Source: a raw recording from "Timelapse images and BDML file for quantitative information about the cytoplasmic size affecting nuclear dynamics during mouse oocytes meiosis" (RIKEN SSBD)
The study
Mouse oocytes with normal, experimentally halved or doubled cytoplasm were followed through meiosis I by 3D confocal time-lapse, to test how cytoplasm size affects the acentrosomal spindle and chromosome alignment.

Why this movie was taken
It is one of several recordings of chromosomes with microtubule-organising centres, and the archive lists this live oocyte as having doubled cytoplasm. Magenta is chromosomes (H2B-mCherry); green is microtubule-organising centres (mNeonGreen-Cep192). The spindle is unlabelled and may be seen side-on, tilted or end-on. The field is 53 µm wide (0.133 µm per pixel), around the chromosomes and smaller than the cell. Each of the 50 frames is a maximum projection of 28 planes 1 µm apart, lightly smoothed and shrunk, with one fixed contrast per channel (gamma 0.8), so depth is lost. Only one time point in two was deposited. The interval and the time of nuclear envelope breakdown are not recorded; 3 or 5 min per original time point, as elsewhere in the study, would give about 294 or 490 min in total (inferred). The chromosome signal is partly saturated. Whole-field shifts may be microscope re-centring (inferred).

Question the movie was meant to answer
In an oocyte with doubled cytoplasm, how do the microtubule-organising centres and chromosomes behave over meiosis I?

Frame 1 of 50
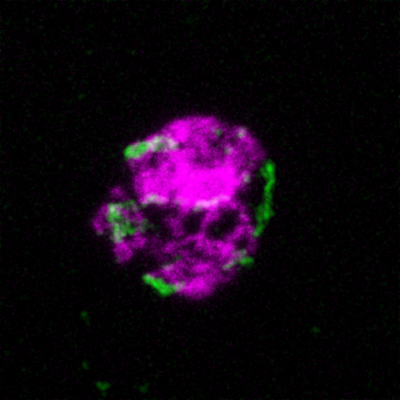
A mouse oocyte builds its meiosis I spindle without centrioles. Acentriolar microtubule-organising centres (MTOCs), marked here by Cep192, nucleate microtubules instead, alongside nucleation near chromatin. In other work on mouse oocytes, MTOCs are stretched along the nuclear surface around envelope breakdown, fragment, and are then sorted outward to form two poles as the paired homologous chromosomes congress to an equator before separating. Doubling the cytoplasm may dilute material from a nucleus of fixed size and enlarge the spindle; the experiment asks whether MTOCs still gather into poles and chromosomes still align.

The oocyte now appears to be at or just around nuclear envelope breakdown, with no bipolar arrangement yet. H2B-labelled chromatin occupies a rounded territory about 24 µm across, as strands and patches surrounding unlabelled spaces plus one dense, saturated mass, so individual bivalents cannot be distinguished. The largest MTOCs lie around its edge as elongated ribbons and plaques, one curving along the border for about 10 µm, which suggests they are still spread along the nuclear surface. MTOCs that seem to overlie chromatin may sit above or below it in projection. A few faint Cep192 foci in the surrounding cytoplasm are probably smaller cytoplasmic MTOCs.

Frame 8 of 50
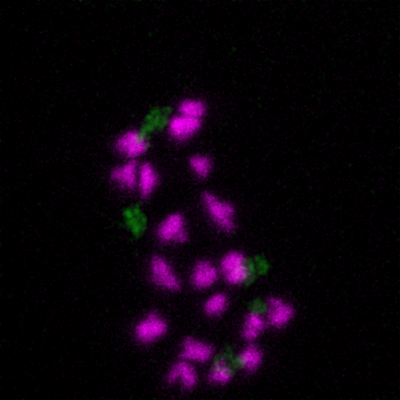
The oocyte has gone from a collapsing nucleus to early prometaphase, with chromosomes dispersed and no poles yet. Chromatin first drew inward to about 16 µm across while some MTOCs stayed outside it, supporting the earlier placement near envelope breakdown. It then resolved into clumps and finally separate bodies, about 19 in view, close to the mouse's 20 bivalents.

The chromosomes have meanwhile spread steadily, but mostly along one direction: the array has doubled in length from about 18 to 38 µm while its width grew only from about 14 to 21 µm. In other mouse oocytes, a growing ball of microtubules pushes bivalents outward, and that probably acts here, although so lopsided a spread suggests the ball is already elongating. Whether the extra cytoplasm makes the spread unusually large needs comparison with a normal-sized oocyte.

The MTOC ribbons have drawn in to about five compact, granular clusters, some lying beside chromosomes. Their number has not risen, so this looks like retraction rather than the KIF11-driven fragmentation that follows envelope breakdown in other mouse oocytes [PMC4501430]. They have not sorted into two groups. Both markers dimmed together midway, so signal loss alone is not evidence of Cep192 leaving MTOCs.

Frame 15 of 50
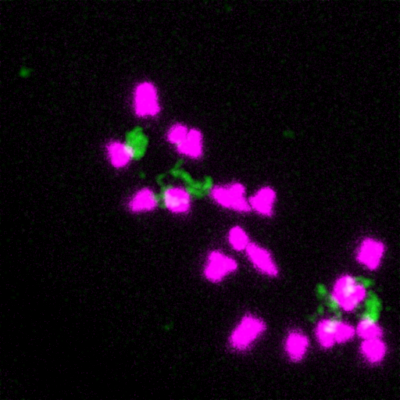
The oocyte is beginning to gather its MTOCs into two groups, although a spindle with an equator has not formed. At one end of the chromosome array, three clusters drew close and merged into a loose network, which has since parted into two pieces about 5 µm apart. At the other end, two clusters stayed separate. The projected distance between the groups grew from about 23 to 31 µm, mostly early, then levelled off.

Most MTOCs also loosened: one opened into a ring about 4 µm wide, and others became granular chains and an open loop. In other mouse oocytes, the kinesin KIF11 fragments MTOCs after envelope breakdown [PMC4501430], and it probably acts here. One cluster did the opposite, rounding up from a ragged patch about 6 µm long into a compact body about 4 µm across, so loosening is not uniform. Both markers brightened together, so this is not evidence of Cep192 recruitment.

Chromosomes, still about 19 bodies, stretched into an array about 50 µm long by midway and held it. Several crowd around the MTOCs and some lie beyond them, so these groups are not yet clean poles. Microtubule growth between the groups probably elongates the array, but tilting could contribute.

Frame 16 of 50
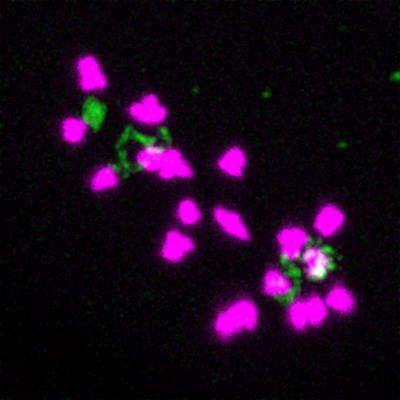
The oocyte continues to break up its MTOCs without pushing the two groups farther apart. At the end where three clusters had merged, the denser of the two remaining Cep192 pieces has opened into granules around and across one chromosome, while its neighbour has become a chain. The two still lie about 5 µm apart, so they neither join nor part, although depth is lost. KIF11 probably still pulls fragments along microtubules, while minus-end gathering motors such as dynein may hold each group together. At the opposite end, the irregular loop opens further, but the compact cluster beside it remains whole, so fragmentation is uneven.

The groups remain about 31 µm apart. Chromosomes, now about 20 bodies, shift individually by up to about 3 µm relative to the array, some drawing together, but show no equator. This suggests changing microtubule contacts rather than coordinated congression. The common displacement of everything, about 7 µm, is probably re-centring or oocyte drift, not spindle migration.

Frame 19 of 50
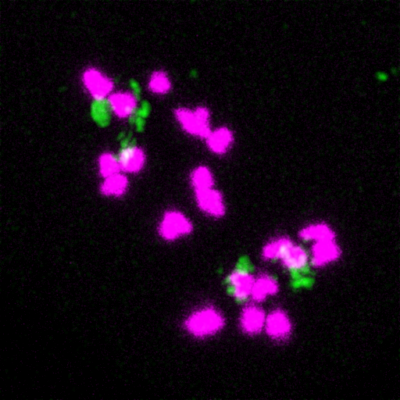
The oocyte keeps remodelling its MTOCs within each group, but does not consolidate them into poles. The loop beside the compact cluster has broken into two granular strands, while that cluster stays whole. At the opposite end, the two MTOC clusters have drifted steadily apart, from about 5 to 8 µm. This fits microtubule-based pulling that still outweighs gathering, perhaps through KIF11, although depth is lost. The groups remain roughly 28 to 30 µm apart, so outward sorting has stalled, or a slight tilt hides it.

The chromosomes, about 20 bodies, change neighbours without aligning. One moved from about 3.5 to 7 µm from the compact cluster, and one apparent clump resolved into two bodies, probably separate bivalents rather than parting homologues. About five bodies stay midway while most remain around the MTOCs, suggesting local microtubule contacts shift before a shared spindle axis positions them.

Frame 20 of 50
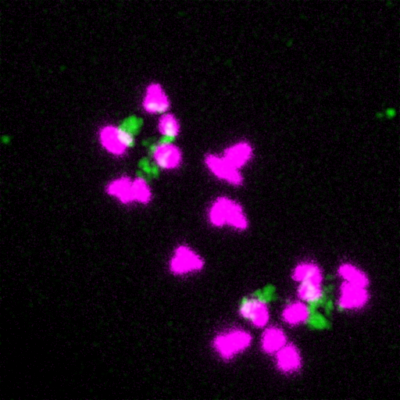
The oocyte keeps chromosomes mobile around MTOC groups that have still not become poles. The groups remain about 28 µm apart, so sorting is still stalled. At the end with two clusters, those clusters stay about 8 µm apart. One chromosome leaves a body beside one cluster and comes to lie near the other, suggesting that its microtubule contacts or the forces on it have changed. The latter cluster has also spread from a plaque into branching granules, supporting continued fragmentation, probably by KIF11.

At the opposite end, two granular strands lie slightly closer together, while the compact cluster remains distinct. About six chromosomes now surround these MTOCs more openly, with the one formerly between the compact cluster and a strand displaced. Individual identities are uncertain after this regrouping.

About five chromosomes stay midway; some change outline, probably through turning or overlap, not homologue separation. No equator forms. The shared movement of roughly 5 µm is probably re-centring or drift.

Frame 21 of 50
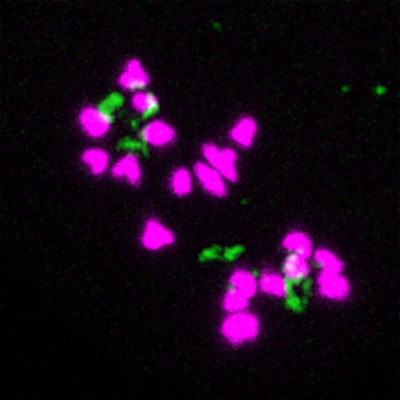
The oocyte loses ground in sorting at one end, while chromosomes between the groups begin to look ordered. There, one MTOC cluster comes off the chromosome it had overlapped and moves about 4 µm inward relative to its neighbours, stretching into two lobes about 6 µm long. It now lies about 11 µm from its partner cluster and about 22 µm from the opposite group, instead of 25 µm, while the partner stays about 31 µm away. It may have been pulled along microtubules from the opposite half, probably by dynein, or released from a chromosome contact; depth is lost.

Midway, the clumps open into about five bodies, supporting overlap rather than homologue separation. Four form a rough row across the line between the MTOC groups, and two are elongated along that line, as expected if opposing microtubules are stretching bivalents. This hints at an equator, but most chromosomes still surround the MTOCs, including six ringing the group opposite the displaced cluster.

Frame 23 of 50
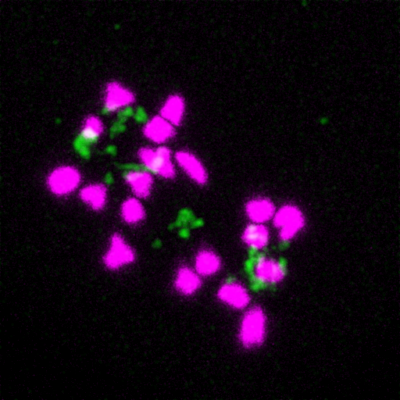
The oocyte continues to lose ground in sorting, now with MTOCs in effectively three places. The displaced cluster keeps moving inward, from about 22 to 14 µm from the opposite group, mostly in one early step. It then stalls about 12 µm from its partner and rounds from a chain into branched granules. This strengthens the case for pulling along microtubules, perhaps by dynein, but the projected distance between the partner and the opposite group also fell from about 31 to 26 µm, so tilting may contribute.

The midway chromosomes shift closer to the opposite group instead of holding a central equator, so the earlier row was not stable. About seven now form a loose, curved band between that group and the displaced cluster, one still elongated. The cluster may be acting as a temporary extra pole, though unlabelled microtubules leave this a guess.

Fragmentation continues: the strands in the opposite group scatter into granules and a thin thread, and the partner cluster now partly encircles a chromosome.

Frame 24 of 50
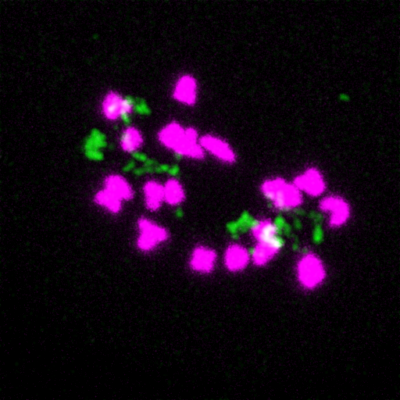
The oocyte regains two-sided MTOC sorting: the displaced cluster reverses, moving about 5 µm relative to its neighbours toward its partner. It now lies about 19 µm from the opposite group instead of about 14 µm, and the 12 µm gap to its partner has shrunk to about 5 µm. If it was acting as an extra pole, it was a brief one. The reversal probably reflects outward pushing by KIF11, or recapture by the partner's microtubules through minus-end gathering. The whole array also turns by about 10° and looks slightly shorter, so tilt may contribute to these distances.

Fragmentation continues as the group reforms: the partner's crescent opens into granules spread across about 9 µm. In the opposite group, granules and thread now form a chain about 7 µm long beside the still-whole compact cluster.

The curved chromosome band breaks up. Chromosomes now flank the MTOCs at both ends, leaving the centre mostly empty, so regained sorting has not yet produced an equator.

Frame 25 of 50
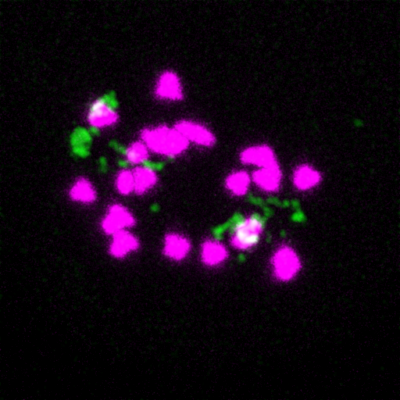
The oocyte holds its regained two-sided sorting while MTOCs keep rearranging within each group. The displaced cluster stays with its partner: it narrows into a short strand that reaches the Cep192-covered chromosome, supporting recapture. The partner's outer granules line up as a thin thread about 7 µm long, probably strung along microtubules. The groups' projected separation barely changes, so gathering within a group proceeds without further pole separation.

In the opposite group, the chain breaks into shorter pieces as a chromosome moves about 4 µm inward to lie among them. Another strand draws in beside a chromosome near the compact cluster, which remains whole.

Chromosomes spread along both flanks rather than forming an equator, and one body separates outward from the clumps near the opposite group. They now outline a nearly empty centre holding one small Cep192 focus. Unlabelled microtubules may fill that space and keep the bivalents at their surface, as in other mouse oocytes, although the projection cannot show this.

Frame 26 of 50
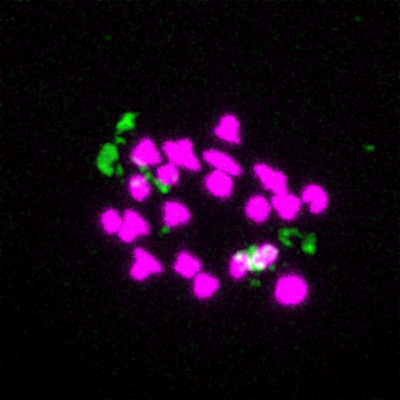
The oocyte makes its cleanest MTOC pole so far at one end, with no further pole separation. In the group with the compact cluster, the chromosome that overlapped the neighbouring MTOC cluster has slid about 3 to 4 µm inward, leaving that cluster bare. The two clusters stay about 5 to 6 µm apart, linked by granules along the array's outer edge, so the pole clears because a chromosome leaves it, not because the MTOCs gather further. Pushing on chromosome arms by microtubules could carry it off, but rotation in depth could also uncover the cluster. One strand still lies among the chromosomes.

The opposite group stays mixed. Its outer thread condenses into a short hook and dense focus, while the formerly recaptured strand draws in to a Cep192-covered pair of chromosomes. That pair was one visible body before, so a hidden bivalent emerged or a neighbour joined it.

Other clumps also open, giving about 20 bodies, the full bivalent number, so this is not homologue separation. They still flank a sparse centre without an equator, although one now sits beside the small inner Cep192 focus.

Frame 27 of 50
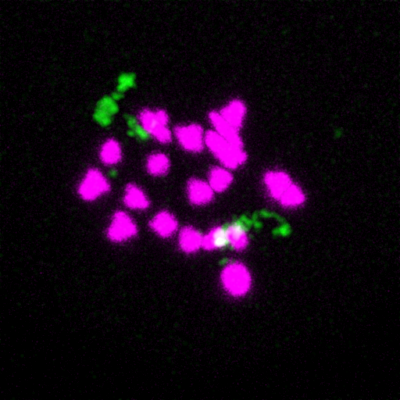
The oocyte is tidying its poles and, for the first time since the brief row earlier, moving chromosomes toward the middle. Near the compact cluster, the remaining strand slides outward until it lies about 5 µm away instead of 7 µm, and the small inner Cep192 focus shifts the same way. This supports minus-end gathering, perhaps by dynein, into one pole.

In the opposite group, granules now bridge the hook and the Cep192-covered chromosomes in a curved chain about 10 µm long, so these MTOCs are linked but not compacted. The groups' separation barely changes, while their axis turns by about 10 to 15°.

About eight chromosomes now form a loose, uneven band across that axis. Several lie side by side and elongated roughly along it, as if stretched by opposing microtubules, and two occupy the formerly sparse centre. Only two remain clumped along one side of the opposite group, where there were four. This looks like early congression, but overlap or rotation could contribute, and others still flank both poles.

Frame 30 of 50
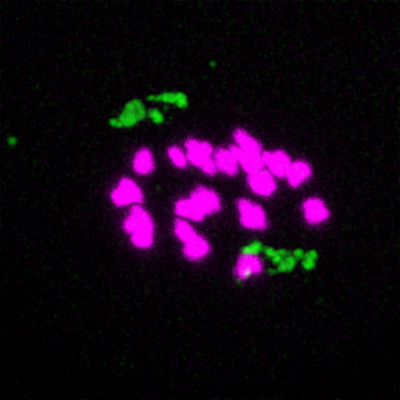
The oocyte now has its clearest bipolar arrangement so far, with chromosomes drawn between two MTOC groups, though no flat equator. The groups move from about 23.5 to 26.5 µm apart over the first two steps and then hold, while the chromosome array shortens along their axis from about 23 to 19 µm, mostly in the last step. This opposite change supports the early congression suggested before, since tilting alone would tend to lengthen or shorten both together.

At the granular pole, a chromosome that had reached the outermost MTOC granules moves about 5 µm inward, and only one body still overlaps Cep192, so kinetochore or chromosome-arm forces are probably carrying bivalents off this pole. The opposite pole is chromosome-free, and its inner strand lies about 3 µm from the compact cluster, down from 5, which fits continued gathering. That cluster, whole until now, stretches a short tail.

Both poles remain about 10 µm wide, as in a barrel-shaped spindle. Between them, about eight chromosomes form an oblique row and the others stay scattered.

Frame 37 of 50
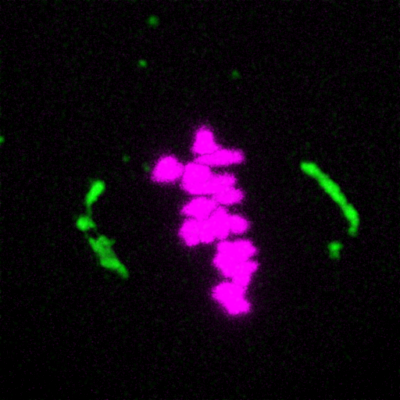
The oocyte has completed its bipolar spindle layout and brought its chromosomes to a metaphase-like equator, so congression succeeds here despite the doubled cytoplasm. The last chromosome overlapping Cep192 moves inward first, then the scattered bivalents close into a plate, narrowing from about 20 to 8 or 9 µm along the axis while the poles spread gradually from 27 to about 31 µm. Many bivalents lie elongated pole to pole, as expected if opposing microtubules now stretch them. Homologues have not separated. The plate remains stepped, with one chromosome about 5 µm off it toward the formerly compact pole, perhaps still adjusting its attachments.

The compact cluster finally opens, and both MTOC groups thin into curved strips about 13 µm across. KIF11 stretching balanced by minus-end gathering could shape such broad, barrel-like poles.

Poles and plate turn together, swinging about 80° after a smaller opposite turn, so the spindle moves as one mechanical unit, or the whole oocyte rotates.

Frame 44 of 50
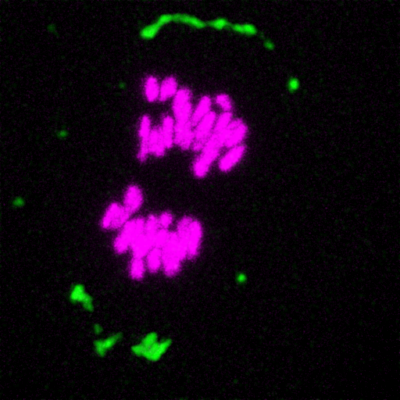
The oocyte enters anaphase I: homologous chromosomes part into two sets, abruptly after a long metaphase-like hold. While the spindle turns another 70° or so, the off-plate chromosome joins a neighbouring row and bivalents stay stretched pole to pole. The plate looks broader as the poles briefly come closer in projection, suggesting tilt rather than lost alignment.

Then, in one sampled step, two chromosome sets appear about 15 µm apart, with no body left midway. In other oocytes, APC/C activation frees separase, which cuts arm cohesin [PMC12436617]; that probably acts here.

The poles simultaneously move from about 31 to 42 µm apart, while each chromosome set ends only about 2 µm nearer its pole. Spindle elongation, perhaps by microtubule sliding, therefore seems to contribute most, although tilt may exaggerate it. The sets are also narrower than the former 25 µm plate.

One MTOC strip lengthens slightly, from about 14 to 16 µm. The formerly compact pole, already two linked parts during the hold, breaks into three separate clusters, so the poles need not be compact for homologues to separate. No cell division is visible.

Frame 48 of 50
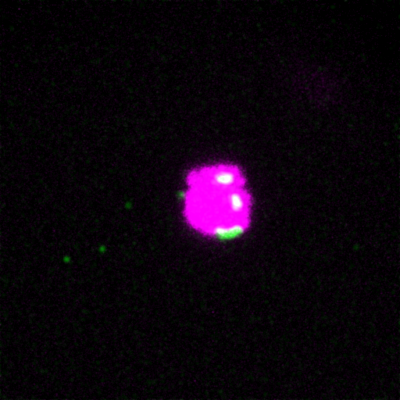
The oocyte completes the wide separation of homologues, then packs the chromosome set that stays in view, much as in telophase. First the sets move from about 15 to 22 µm apart while the poles come no farther apart, about 42 then 37 µm in projection; each set closes on its MTOCs, from roughly 13 to 7 or 8 µm. This poleward movement, probably through kinetochore microtubule shortening, adds to the earlier spindle elongation. In the next step the sets lie at least 26 µm apart, with the far one running off the edge of the field, while the nearer set's MTOCs come to lie against its chromosomes.

That nearer set then rounds up: its long axis shortens from about 13 to 10 or 11 µm while its width hardly changes. It passes through a ring with a gap into a dense mass carrying three Cep192 patches over or against it. Chromosomes probably cluster as the spindle's pulling relaxes, though a turn toward end-on would also shorten it and show a ring.

The other set stays broad, arching over about 19 µm, and its H2B and Cep192 signals fade together until both nearly vanish. It has probably left the imaged depth, which also makes the shorter later separations unreliable. Polar-body formation cannot be judged without a membrane marker.

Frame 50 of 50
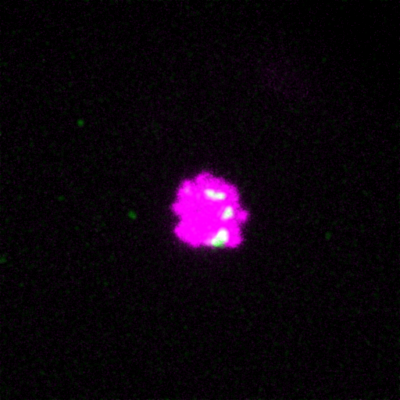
The oocyte keeps the chromosome set that remains in view condensed and clustered, with no sign of a nucleus re-forming. This fits the mouse oocyte's direct passage from meiosis I to meiosis II without an interphase [PMC12436617]. The set's edge becomes more lobed and one chromosome protrudes, but the mass stays about 10 µm across, so there is no clear loosening toward a meiosis II spindle, and a small turn could account for the new outline. Without a membrane marker, it is not known whether this set stays in the oocyte or goes to the polar body.

The three main MTOC patches persist and draw closer, the outer two going from about 7 to 6 µm apart, mostly in the first step. One moves from the rim over the chromatin, so minus-end gathering may continue, or the set may have tilted.

The other set reappears faintly about 23 µm away, then dims again, supporting the view that it lies near or beyond the imaged depth, not that it was lost.

Overall, this doubled-cytoplasm oocyte sorts MTOCs haltingly, yet aligns its chromosomes and separates two sets. Delay or accuracy needs controls and chromosome counts.

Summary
The oocyte builds its meiosis I spindle without centrioles: Cep192-marked MTOCs and microtubules organise two poles, between which bivalents align. Times count from frame 1 and assume 6 or 10 min per frame (inferred); the longer fits better with anaphase I about 8 h after envelope breakdown in other mouse oocytes [PMC12436617]. Near nuclear envelope breakdown, MTOCs lie as ribbons around the chromatin. By frame 8 (42 or 70 min) they have drawn in to clusters while bivalents disperse, probably pushed outward by growing microtubules. Two MTOC groups form by frame 15 (84 or 140 min), but sorting stalls and briefly reverses, with MTOCs in three places at frame 23 (132 or 220 min), before two-sided order returns in frame 24. Fragmentation, probably by KIF11, and minus-end gathering likely compete here. Chromosomes draw between the poles by frame 30 (174 or 290 min) and form a plate by frame 37 (216 or 360 min). Homologues have separated by frame 44 (258 or 430 min), and one chromosome set clusters by frame 48 (282 or 470 min), staying condensed to the end.

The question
The movie answers partly. It clearly shows the sequence in one oocyte listed as doubled: MTOC ribbons draw in to clusters (frames 1–8), loosen and sort haltingly into two groups (8–24), and form broad poles (30–37). Chromosomes disperse, linger around MTOCs, then congress; one remains about 5 µm off the plate at frame 37 but joins before the homologues separate (by 44). Doubled cytoplasm therefore did not prevent bipolarity, alignment or separation here.

It cannot show what size caused. Halting sorting is not by itself a size effect: normal mouse oocytes also make several attempts before a stable bipolar spindle [PMC7253481], and the apparent electrofusion control likewise carries MTOCs between its ends before two poles form. Metaphase poles lie about 31 µm apart here and in two other doubled recordings, against about 25 µm in that control, which hints at a longer spindle. The 50 µm dispersal exceeds the control (about 30 µm) but also the other doubled oocytes (about 30 and 34 µm), so it may be particular to this cell. One control, projection and unknown intervals keep these as hints. Saturation prevents chromosome counts at anaphase, and one set leaves the field and then the imaged depth, so segregation accuracy and polar-body formation remain unknown.

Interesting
1. One MTOC cluster moves inward and then rejoins its partner (frames 21–25). It may act as a temporary third pole, stretching sorting out. The excursion is fairly secure, its polar role is a guess, and tilt may exaggerate it. Labelled microtubules, 3D tracking and partial dynein or KIF11 inhibition would test this across cytoplasm sizes.

2. One cluster rounds up while the others loosen (by frame 15) and stays compact long afterwards, yet its end becomes chromosome-free first (frames 26–30). Both poles then thin into strips about 13 µm wide, against 5 to 8 µm in the control; of two other doubled oocytes, one has a similar strip and the other compact poles. Uneven fragmentation may make the two poles mature differently. The asymmetry is clear here, but cause and generality are uncertain. Following many oocytes, or laser-cutting that cluster, would test it.

3. Early separation comes mainly with pole spreading (by frame 44), and chromosomes close on their poles one frame later (45). This suggests spindle elongation precedes much of the poleward movement. Confidence is low to moderate: sampling is coarse, depth is lost, and another doubled oocyte shows both kinds of movement within its first separated frame. Faster 3D imaging with kinetochore labels and marked microtubules would test this order.

